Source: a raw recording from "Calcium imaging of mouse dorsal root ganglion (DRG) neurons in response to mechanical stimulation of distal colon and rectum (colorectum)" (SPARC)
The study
The authors keep mouse colorectum, spinal nerves and T12 to S1 DRGs connected ex vivo in 32–34°C Krebs solution, stimulate the colorectum mechanically and then chemically, and image DRG neurons to characterise colorectal afferents and map where they lie.

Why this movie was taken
It is one of many recordings across ganglia, animals and stimuli, not chosen for what it shows. It films the L2 DRG of mouse 20200828 (zymosan group; treatment not explained, sex and age not given). The stimulus, read from the file name, is probably graded colorectal distension (15 to 60 mmHg steps); onset times are not recorded. VGLUT2 sensory neurons express GCaMP6f (brighter when calcium rises); only a small share of a ganglion's neurons serve the colon. Widefield. Left: fluorescence, reduced in size. Right: same field, aligned, each spot's rise over baseline relative to its surroundings (black none, white 6%), lightly smoothed; it hides field-wide changes, and focus shifts, movement or debris can light it up. Rings or crescents during shifts are probably dust. 175 frames, one in 7 of 1225 kept, so brief events can be missed. No time stamps (complete recordings in this series last about 30 to 35 s); scale unknown.

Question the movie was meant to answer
Do any neurons in this ganglion change their calcium signal during colorectal stimulation, and if so where and when?

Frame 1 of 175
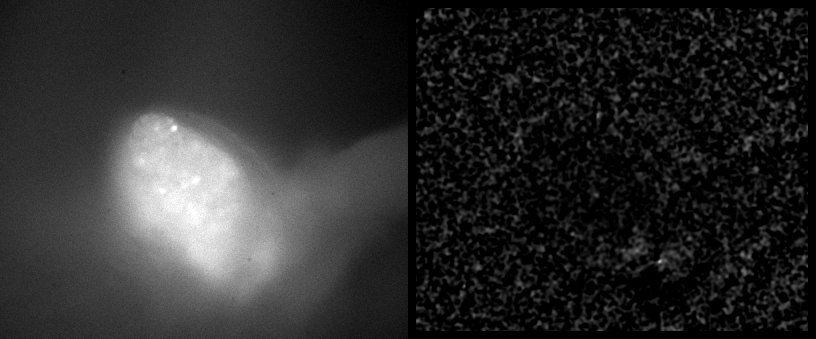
The L2 dorsal root ganglion houses the cell bodies of sensory neurons, each with one axon that splits toward the periphery and the spinal cord. Here it forms the bright oval, and the dimmer band leaving its side is probably spinal nerve or root. Colorectal afferents at this level are known to reach the gut mainly through the lumbar splanchnic pathway. Distension opens mechanically gated channels in their endings. If the spikes travel back to the ganglion and invade the soma, voltage-gated calcium channels open, calcium binds GCaMP6f and the cell brightens. Somata do not normally synapse on one another, so a response should appear as separate cells lighting up, perhaps at different pressures.

For now the ganglion looks quiet. Its diffuse glow comes from many GCaMP6f-expressing neurons blurred together in widefield. A few compact bright spots near one pole and mid-ganglion could be cells with high expression or resting calcium, but they show no matching rise over baseline, so brightness alone does not mark them as active. The change map is mostly noise; one tiny point near the opposite pole's margin is small for a soma and lies along a faint edge, so slight movement or debris is likelier than firing. No colorectal response can be identified yet.

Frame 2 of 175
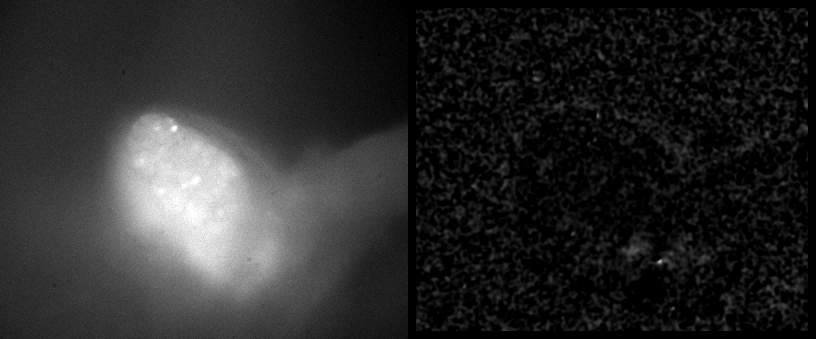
The ganglion's neurons remain essentially at rest: no soma-sized spot appears against the blurred GCaMP6f glow, and the compact bright cells near one pole and mid-ganglion still show no rise of their own. Only about a fifth of a second has probably passed, so a colorectal volley could easily be yet to come.

The tiny point near the opposite pole persists in the same place at similar strength. Persistence makes random camera noise unlikely, but with no onset seen it does not make the point a firing neuron; a fixed speck or a slight tissue shift since the baseline still fits better. Beside it, a faint diffuse patch stands out a little more clearly than before. This could be a deeper neuron blurred by scatter, or just a small change in focus or position. A calcium response would need a distinct rise followed by a slower decay, and neither is visible yet.

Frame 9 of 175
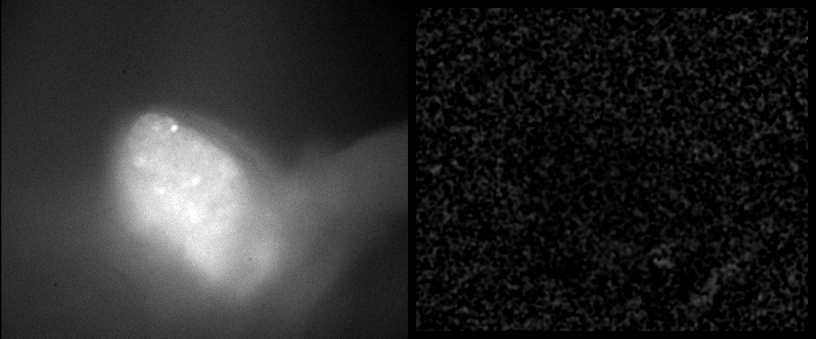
The ganglion's neurons still show no colorectal response; what changed over this second or so is better explained by tissue moving or tilting slightly. The tiny point near the far pole held steady, then weakened and broke into a small crescent around a dark centre. It sits on a dark speck visible in the fluorescence image, so I would now read it as dust displaced relative to the tissue rather than a cell.

The diffuse patch beside it faded over the same frames. A deep neuron's calcium falling back to rest could look like this, but the shared timing and the absence of any seen onset favour a shift. A faint oblique streak has meanwhile appeared outside the ganglion, along the border of the probable nerve or root, elongated like an edge and unlike a soma. Bath flow or a pull through the attached nerve could cause this, though neither can be identified here. The compact bright cells show no rise of their own.

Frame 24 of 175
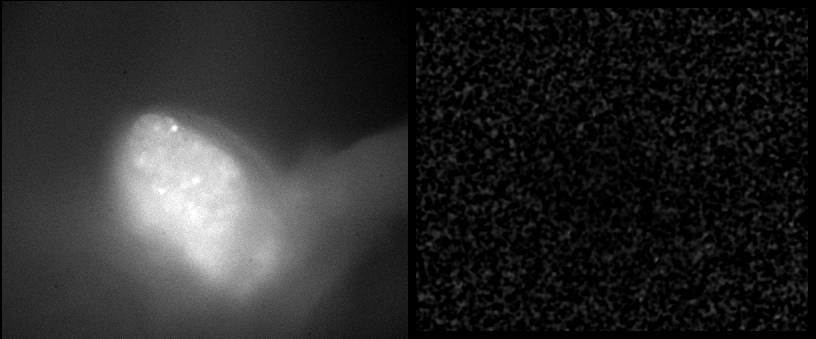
The ganglion has stayed displaced for roughly three seconds, and its sensory neurons give no detectable response. The dark speck, which sits on the optics and so works as a ruler, jumped relative to the tissue about three seconds ago by roughly half the width of a small soma, and has remained near that new offset. A position held this steadily suits a sustained pull through the attached nerve better than bath flow or a gut contraction that comes and goes. Recordings in this series whose names state distension show similar held shifts, and similar preparations use pressure steps of 5 s (PMC6513768), so this is probably a first step, though no pressure record confirms it.

The streak along the nerve or root border vanished, came back faintly, then vanished again while the hold continued. Its flicker therefore reflects small frame-to-frame jitter more than tissue settling back. No soma-sized spot rises above noise and the compact bright cells keep a steady glow. If distension has begun, it has recruited no visible L2 soma; a weak, deep or ganglion-wide response could be missed.

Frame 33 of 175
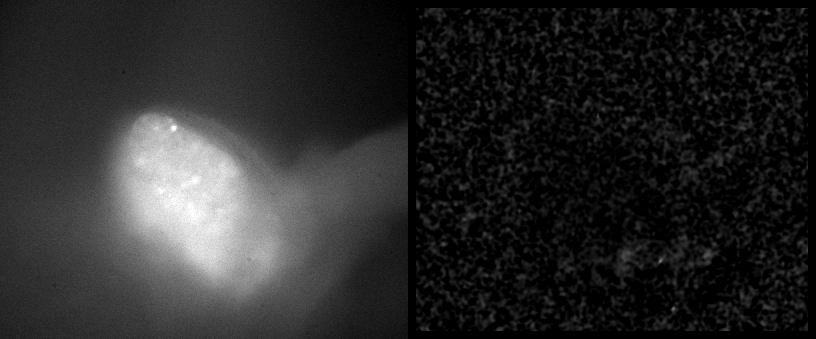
The ganglion has just returned to the position it held at the start of the recording, so the sustained pull on it was probably released; no sensory neuron has given a convincing calcium response. It stayed displaced for about four to five seconds, then came back within one sampled frame (about 0.2 s). As it did so, the two broad, faint patches near opposite margins of the far pole, the weak haze between them and the point on the dark speck looked as they did in the opening frames. The patches had begun to strengthen slightly before the jump.

Neurons sharing an off-response to the end of a distension step could brighten together, and deep somata would look diffuse. But these patches have no soma-like outline, and they repeat what the tissue looked like at this position before any shift. Margins displaced from the baseline image explain them more simply. A hold of this length ending abruptly fits a pressure step being vented. The compact bright cells show no rise of their own.

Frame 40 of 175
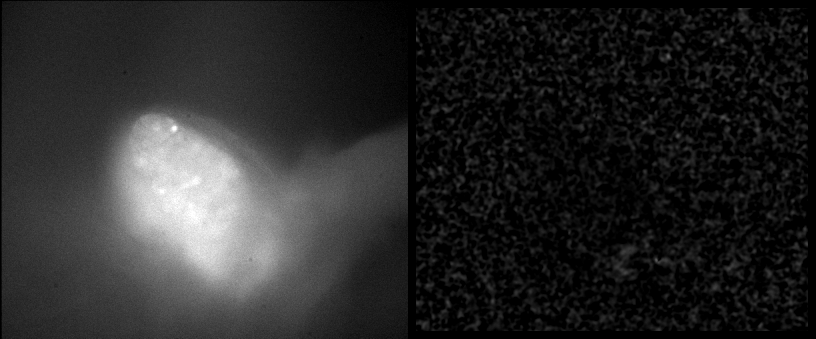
The ganglion rested near its starting position for about a second and a half and has now been pulled away again; its sensory neurons still give no convincing response. The two far-pole patches did not behave alike while it rested. The one nearer the nerve or root lost strength within a few tenths of a second and then flickered, along with the oblique band. The other held until the new shift began, then weakened in the same sampled frame in which the speck jumped relative to the tissue.

A blurred, deep neuron clearing calcium could fade like the longer-lived patch, so it cannot be excluded. However, its end coincides with displacement, it has no soma outline, and the point on the dark speck changed shape over the same frames. An abrupt second shift after a short rest suits a second distension step tugging the nerve, better than tissue ringing down after a single knock. The compact bright cells, which would show a focal calcium rise most clearly, stay steady.

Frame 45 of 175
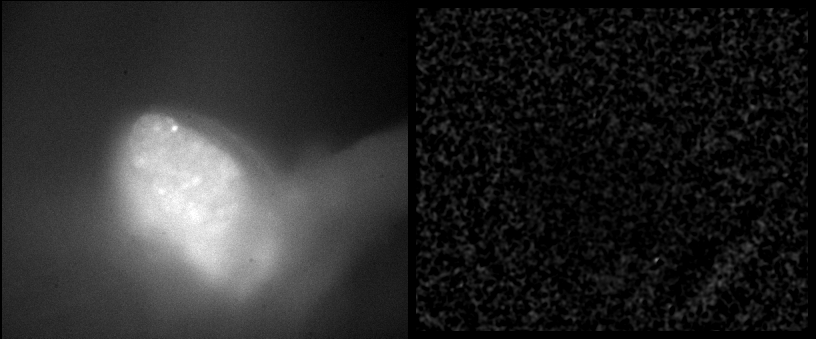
The L2 ganglion and its attached nerve or root are held in the displaced position for a second time, and no sensory neuron has given a convincing response. Just after the shift, the streak along the nerve or root border came on, lasted about two sampled frames, sank, and is now back slightly weaker. Calcium bound to GCaMP6f usually takes longer than this to clear after a strong volley, and active axons should brighten the trunk itself rather than one edge of it. A displaced border seen through small frame-to-frame jitter fits better, because the speck shows the tissue has not swung back between these appearances.

The longer-lived patch at the far pole sank as the displacement took hold, without a second rise, so it is weaker still as a candidate deep neuron. If this hold is a distension step, it has so far recruited none of the compact bright cells, which remain steady.

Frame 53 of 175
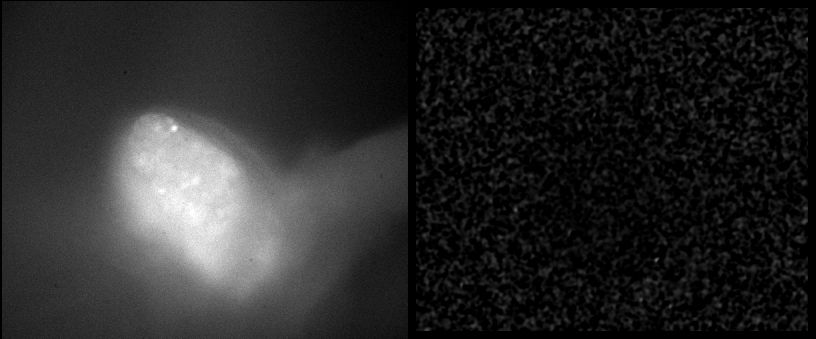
The L2 ganglion remains held in its displaced position, and its sensory neurons are still without a detectable response about nine to ten seconds in. The border streak has faded, with only a weak return, yet the speck shows that the tissue has not moved back. The fading therefore does not mark relaxation of the nerve; the streak is simply too faint to follow reliably from frame to frame.

No soma brightened over the couple of seconds since the pull began, so the shift brought no visible afferent volley with it. Slowly adapting colorectal afferents would be expected to keep firing through a held step, and rapidly adapting ones to fire near its start; neither pattern is visible. The colon-serving neurons here may be few, deep or below threshold, or their signals too small for this view. The point on the dark speck stayed small, as dust would, and the compact bright cells kept their steady glow.

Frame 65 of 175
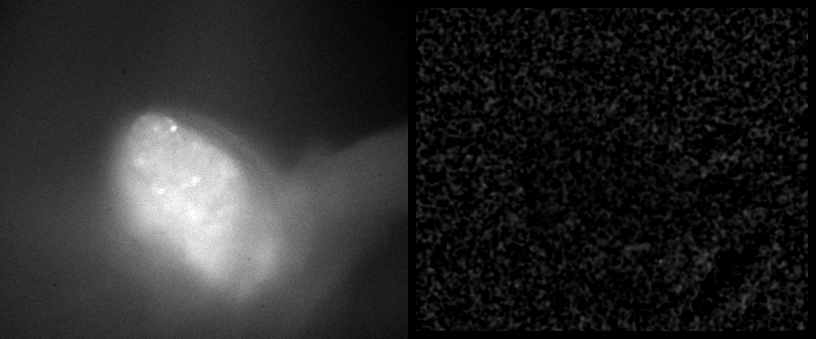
The ganglion has returned to its starting position, probably because the second sustained pull was released; no sensory neuron has shown a detectable calcium response. It had stayed displaced for about four to five seconds, much as long as the first time, while the neurons looked at rest. As it moved back within a sampled frame or two, a faint haze rose in bands around the ganglion–nerve junction and trunk, with an oblique strip beside it falling quiet. Axons carrying a volley could brighten the trunk, but a rise paired with a neighbouring loss fits a border displaced from its baseline place.

The speck moved back relative to the tissue at the same moment. Two holds of nearly equal length, separated by a short rest, look imposed from outside; timed pressure steps would do this, while gut contractions would usually vary more. With no pressure record, that remains an inference. The trunk shifts slightly against the ganglion, as expected if the force comes through the nerve. No responding soma marks either step.

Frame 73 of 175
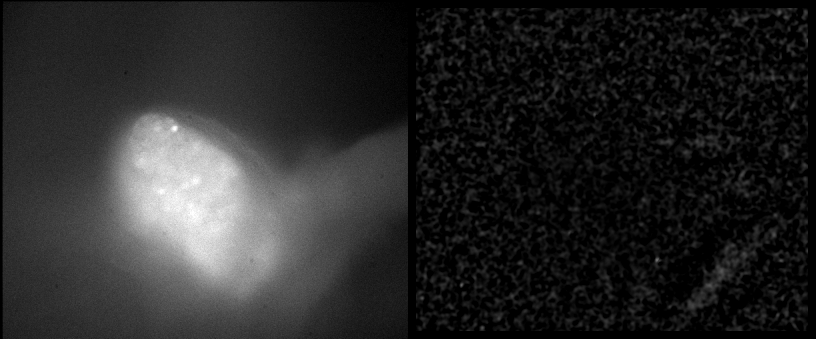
The L2 ganglion stayed near its starting position for about a second and a half, then was pulled away a third time; no sensory neuron shows a convincing calcium response. During the rest, the haze and patch on the ganglion side of the trunk border faded but did not vanish. In the last sampled step the border streak came on abruptly, roughly where the quiet strip had been, and the tissue on its ganglion side fell dark.

This swap of gain and loss supports a border moving between two positions. Calcium entering axons would brighten the trunk without needing a loss beside it. The speck jumped relative to the tissue in the same frame, and the rest before it lasted about as long as the previous one, so the movement keeps a regular beat. That fits a third distension step. The patch beside the strip went with the rest position, so it is a poor candidate for a deep soma. The compact bright cells stay steady.

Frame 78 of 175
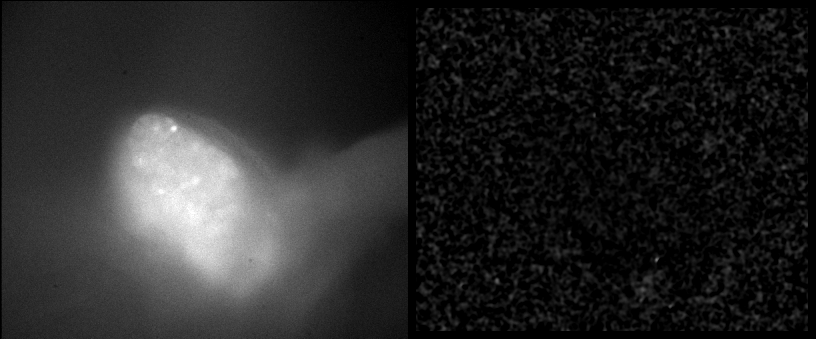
The L2 ganglion and its nerve or root are held displaced for a third time, and no sensory neuron has given a convincing calcium response. The trunk-border streak was strong for two sampled frames and then flickered at lower strength, although the speck shows the tissue still held away. GCaMP6f rarely clears and rises again that fast after a strong volley, so jitter at a displaced border remains the better reading.

A faint, diffuse patch within the far pole, near its margin, came on with this shift and has stayed while the streak flickered. It also appeared more faintly in the earlier holds, and it is a different site from the patch seen at the rest position. A deep neuron firing more strongly at each distension step could look like this, and a larger pull on the nerve at each step would also produce it. The shared onset with the shift, the lack of a soma outline and the steady plateau favour displaced tissue. The compact bright cells remain steady.

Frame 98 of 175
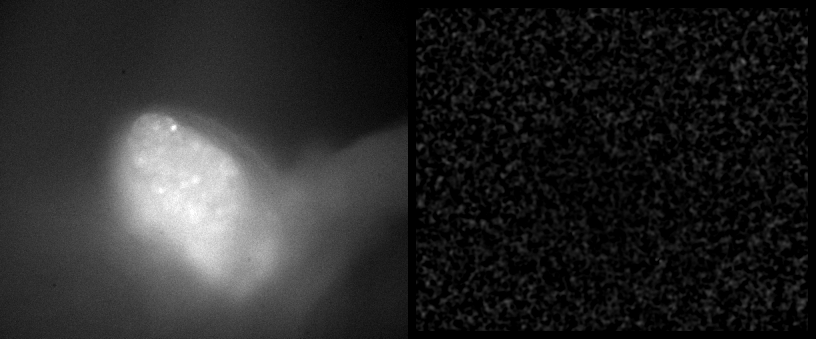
The L2 ganglion has returned to its starting position for the third time, and the far-pole patch that might have been a deep neuron went with it. The patch lasted through the whole hold of about five seconds, then dropped within about half a second as the speck moved back relative to the tissue and the border streak faded. Dust and a nerve edge do not share a neuron's calcium clearance, so their common change points to tissue moving back.

The ganglion has now been held away three times for nearly equal periods, with short, equal rests between. Pressure steps of 5 s are used in closely similar preparations (PMC6513768), so the holds probably mark successive distension steps transmitted through the nerve. The nerve or root also shifted further against the ganglion in this third hold than in the first, as rising pressure would cause. Yet no soma has shown a separate rise and decay, so distension has recruited no identifiable colorectal afferent here, although a small signal beneath the movement cannot be excluded.

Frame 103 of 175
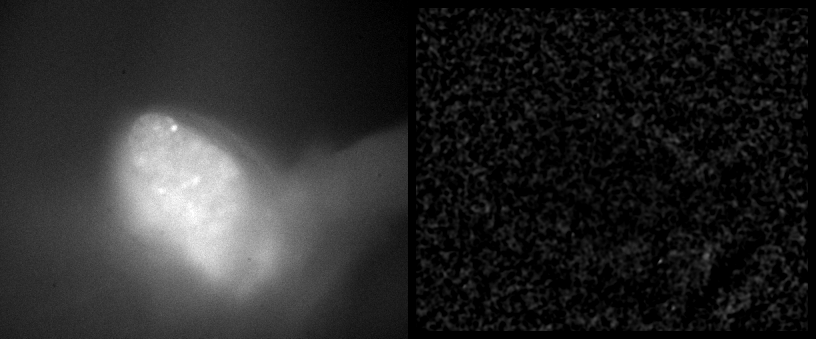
The L2 ganglion and its nerve or root stayed at their starting position for this whole second, and no sensory neuron gave a convincing calcium response. In the last step, haze rose on the ganglion side of the trunk border, with a dark oblique strip beside it and a slightly brighter patch at the strip's edge. The speck did not move relative to the tissue, so this is not a new displacement; small jitter or a slight change at the trunk border is likelier.

That patch lies about where brief ones showed during the earlier rests. A deep neuron firing each time distension is released could reappear at one site. However, the patch again comes with the haze and the dark strip, which belong to the tissue border at this position. The compact bright cells show no rise. If the holds are pressure steps, the colon is probably between steps now, and no soma shows an off-response.

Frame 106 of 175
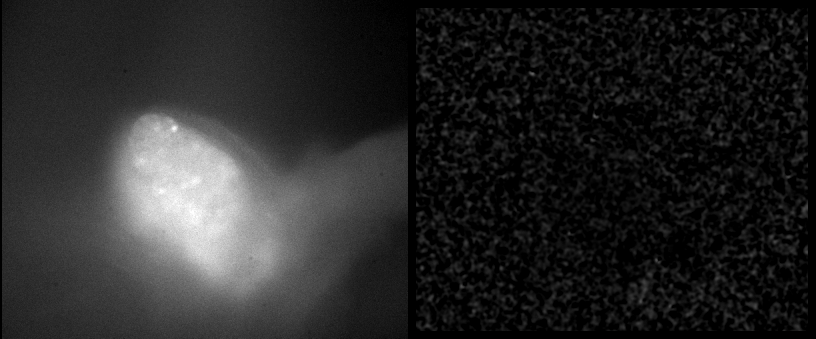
The L2 ganglion and its nerve or root have been pulled away for a fourth time, and no sensory neuron gave a convincing calcium response. The haze, the dark strip and the patch at its edge lasted one more sampled frame. The tissue then shifted, with the speck jumping relative to it, and all three sank almost to noise. Calcium in a strongly driven soma would usually clear more slowly, and its decay would not refill a dark strip beside it, so that patch is best read as a displaced edge.

The rest before this shift again lasted about a second and a half, which keeps the regular beat and suits a fourth distension step. A faint patch is now present near the far-pole margin, roughly where one appeared in the earlier holds. It could be a dim, deep neuron, but its return with the shift points to tissue moving. The compact bright cells show no rise, so recruitment by distension remains undetected.

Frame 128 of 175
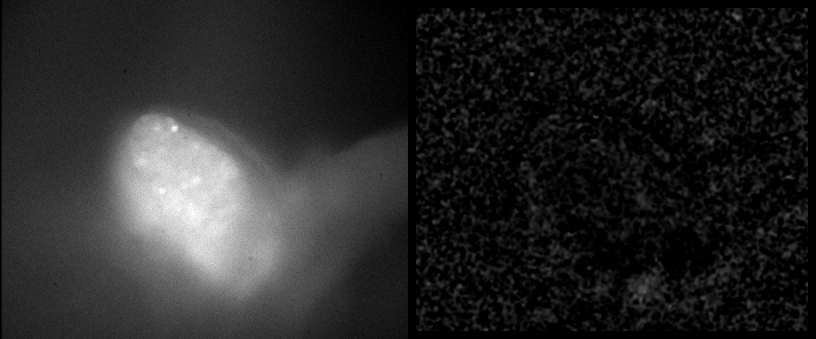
The L2 ganglion has been held away from its starting position for the whole interval, a fourth hold, and no sensory neuron has given an identifiable colorectal response about 22 to 26 seconds in. The patch at the far-pole margin is stronger than in any earlier hold, and tissue beside it, toward the ganglion's interior and the nerve side, is darker. If pressure rises with each step, a larger pull on the nerve would enlarge both changes; this would then be the highest step.

Slowly adapting colorectal afferents can keep firing while distension is held, so a deep, blurred neuron could also last this long. However, the patch has no soma outline, it begins with the shift, and the ganglion's whole outline changes along with it. A firing neuron would not redraw the margin of its ganglion. The compact bright cells show no rise. High-threshold colonic afferents would be expected to join at noxious pressures, so either few have visible somata here or their signals are hidden by blur and movement.

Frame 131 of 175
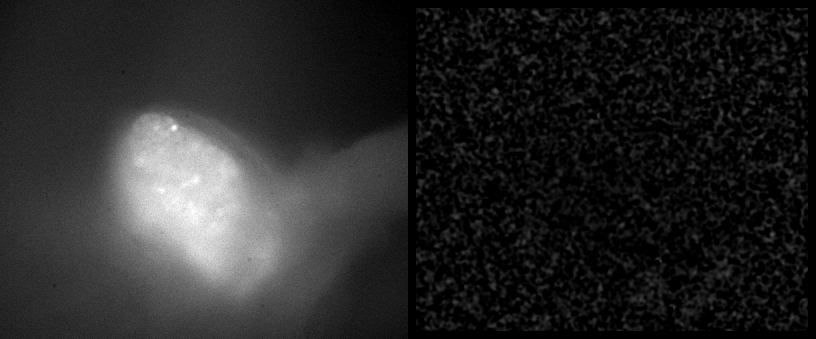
The L2 ganglion has returned from its fourth hold to close to its starting position, and the far-pole patch fell with it, leaving no sensory neuron with a convincing calcium response. The speck moved back relative to the tissue in one sampled frame, while the patch and the dark tissue beside it weakened over about half a second. A deep soma clearing calcium after several seconds of firing could fade this fast only if the load were small, and its decay would not refill the losses toward the interior and nerve side.

As the patch weakened, a fainter one showed briefly at the nerve side of the far pole, more like an edge passing through than a newly recruited neuron. Four holds of nearly equal length match the four pressures read from the stimulus name (15 to 60 mmHg), so this return probably marks the end of the last distension step. If so, the ganglion's visible somata passed through all four steps without a clear response.

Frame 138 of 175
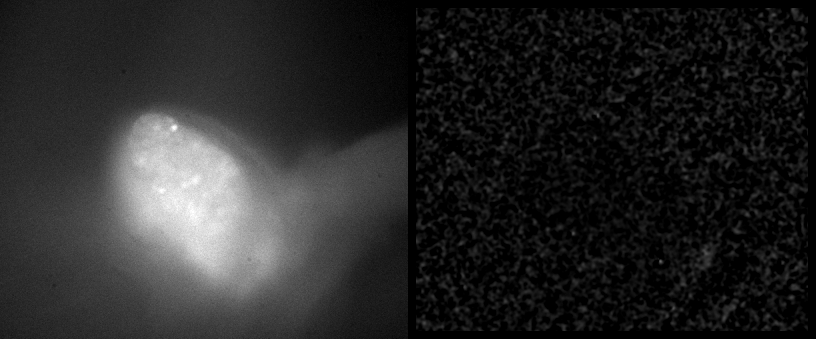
The L2 ganglion and its nerve or root have stayed near their starting position and are slowly settling there; no sensory neuron shows a convincing calcium response. Over the first few tenths of a second a faint oblique patch rose at the nerve-side margin of the far pole, with a quiet strip and a weaker band beyond it, and it has persisted with flicker. The speck has kept a constant offset from the tissue, so no new shift has begun, and the remaining drift is small.

Repeated bursts from one deep colonic afferent could make such a patch wax and wane. However, it lies just outside the bright cell-filled oval, is stretched along the trunk's direction, and comes with the quiet strip, as in the earlier rests between holds. That favours a tissue border sitting slightly away from its baseline place. The compact bright cells show no rise. If the last distension step has ended, no soma shows a delayed response so far.

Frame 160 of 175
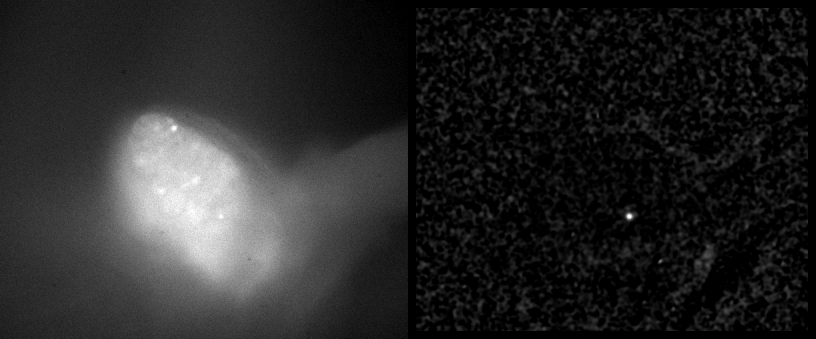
A sensory neuron in the L2 ganglion has probably fired, giving the first convincing calcium rise, about 27 to 32 seconds in. A compact spot appeared inside the cell-filled oval, between mid-ganglion and the far pole, over the last four sampled frames (about 0.7 s). Its fluorescence relative to its surroundings climbed unevenly, by about 4%, then 9%, then 12%, as summing spikes would do when voltage-gated calcium channels load GCaMP6f. It is about as small as the compact bright cells, and no bright cell stood there before.

Movement explains it poorly. The ganglion has kept its position since the fourth hold ended, the site showed no change through any of the four holds, and the other compact cells did not rise. A drifting fluorescent particle remains possible. If the holds are the distension steps, this cell was silent through all of them and began firing roughly five seconds after the last one. Spontaneous firing or a delayed after-discharge would fit better than direct drive by distension. A slower decay at a fixed position would support calcium.

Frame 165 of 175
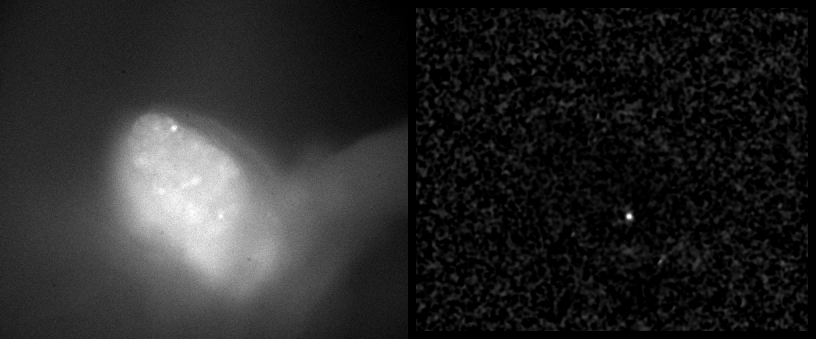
The sensory neuron still carries raised calcium and has probably fired again. Its signal stayed near 12% above its surroundings for about half a second, fell by about a third for two sampled frames, then regained its peak within one frame (about 0.2 s). The other compact cells did not dip with it and the ganglion did not shift, so a focus change is an unlikely cause. Calcium starting to clear and then being topped up by further spikes would do this.

The spot has held the same place inside the cell-filled oval for about a second, so a drifting particle is less likely, though one that landed and stuck could not easily dim and recover. The haze and strip by the trunk border flickered in the meantime without affecting it. In similar preparations GCaMP6f in these somata resolves single spikes at up to about 4 Hz (PMC6513768), so a short, irregular discharge is plausible, though sampling here is too sparse to count spikes. No other soma joined, and its link to the colon remains unproven.

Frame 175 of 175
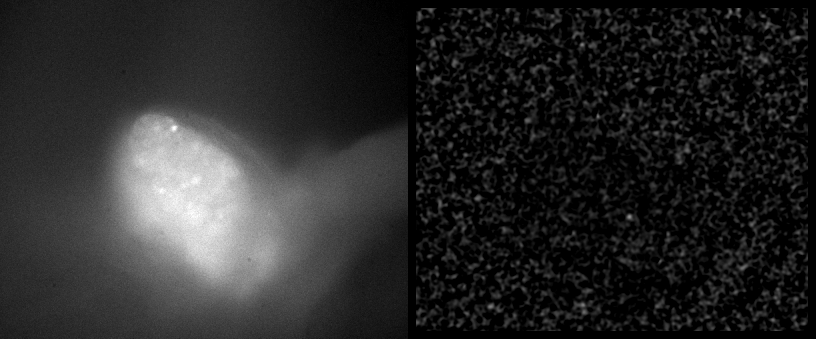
The neuron dipped once more, recovered, and is now clearing its calcium, which makes a real response much the best reading. About half a second into this interval its signal fell from roughly 12% to 8% above its surroundings, returned to 12% within one sampled frame, then declined in place over the last second or so. About 45% of the peak remains at the end, so the recording stops before the cell recovers. Spiking probably slowed or stopped, letting pumps and mitochondria remove calcium and GCaMP6f release it. No tissue shift accompanied the fade.

A second recording of the same ganglion, apparently at another focal depth, shows a spot at the same place rising and slowly falling, so a stray particle is very unlikely. In this recording the response began late and had lasted about three to four seconds when filming ended. It came after four holds that probably mark the distension steps, and the other compact cells stayed steady throughout. Spontaneous bursting or a delayed after-discharge fits the timing better than direct drive by a pressure step, and whether this cell serves the colon remains unproven.

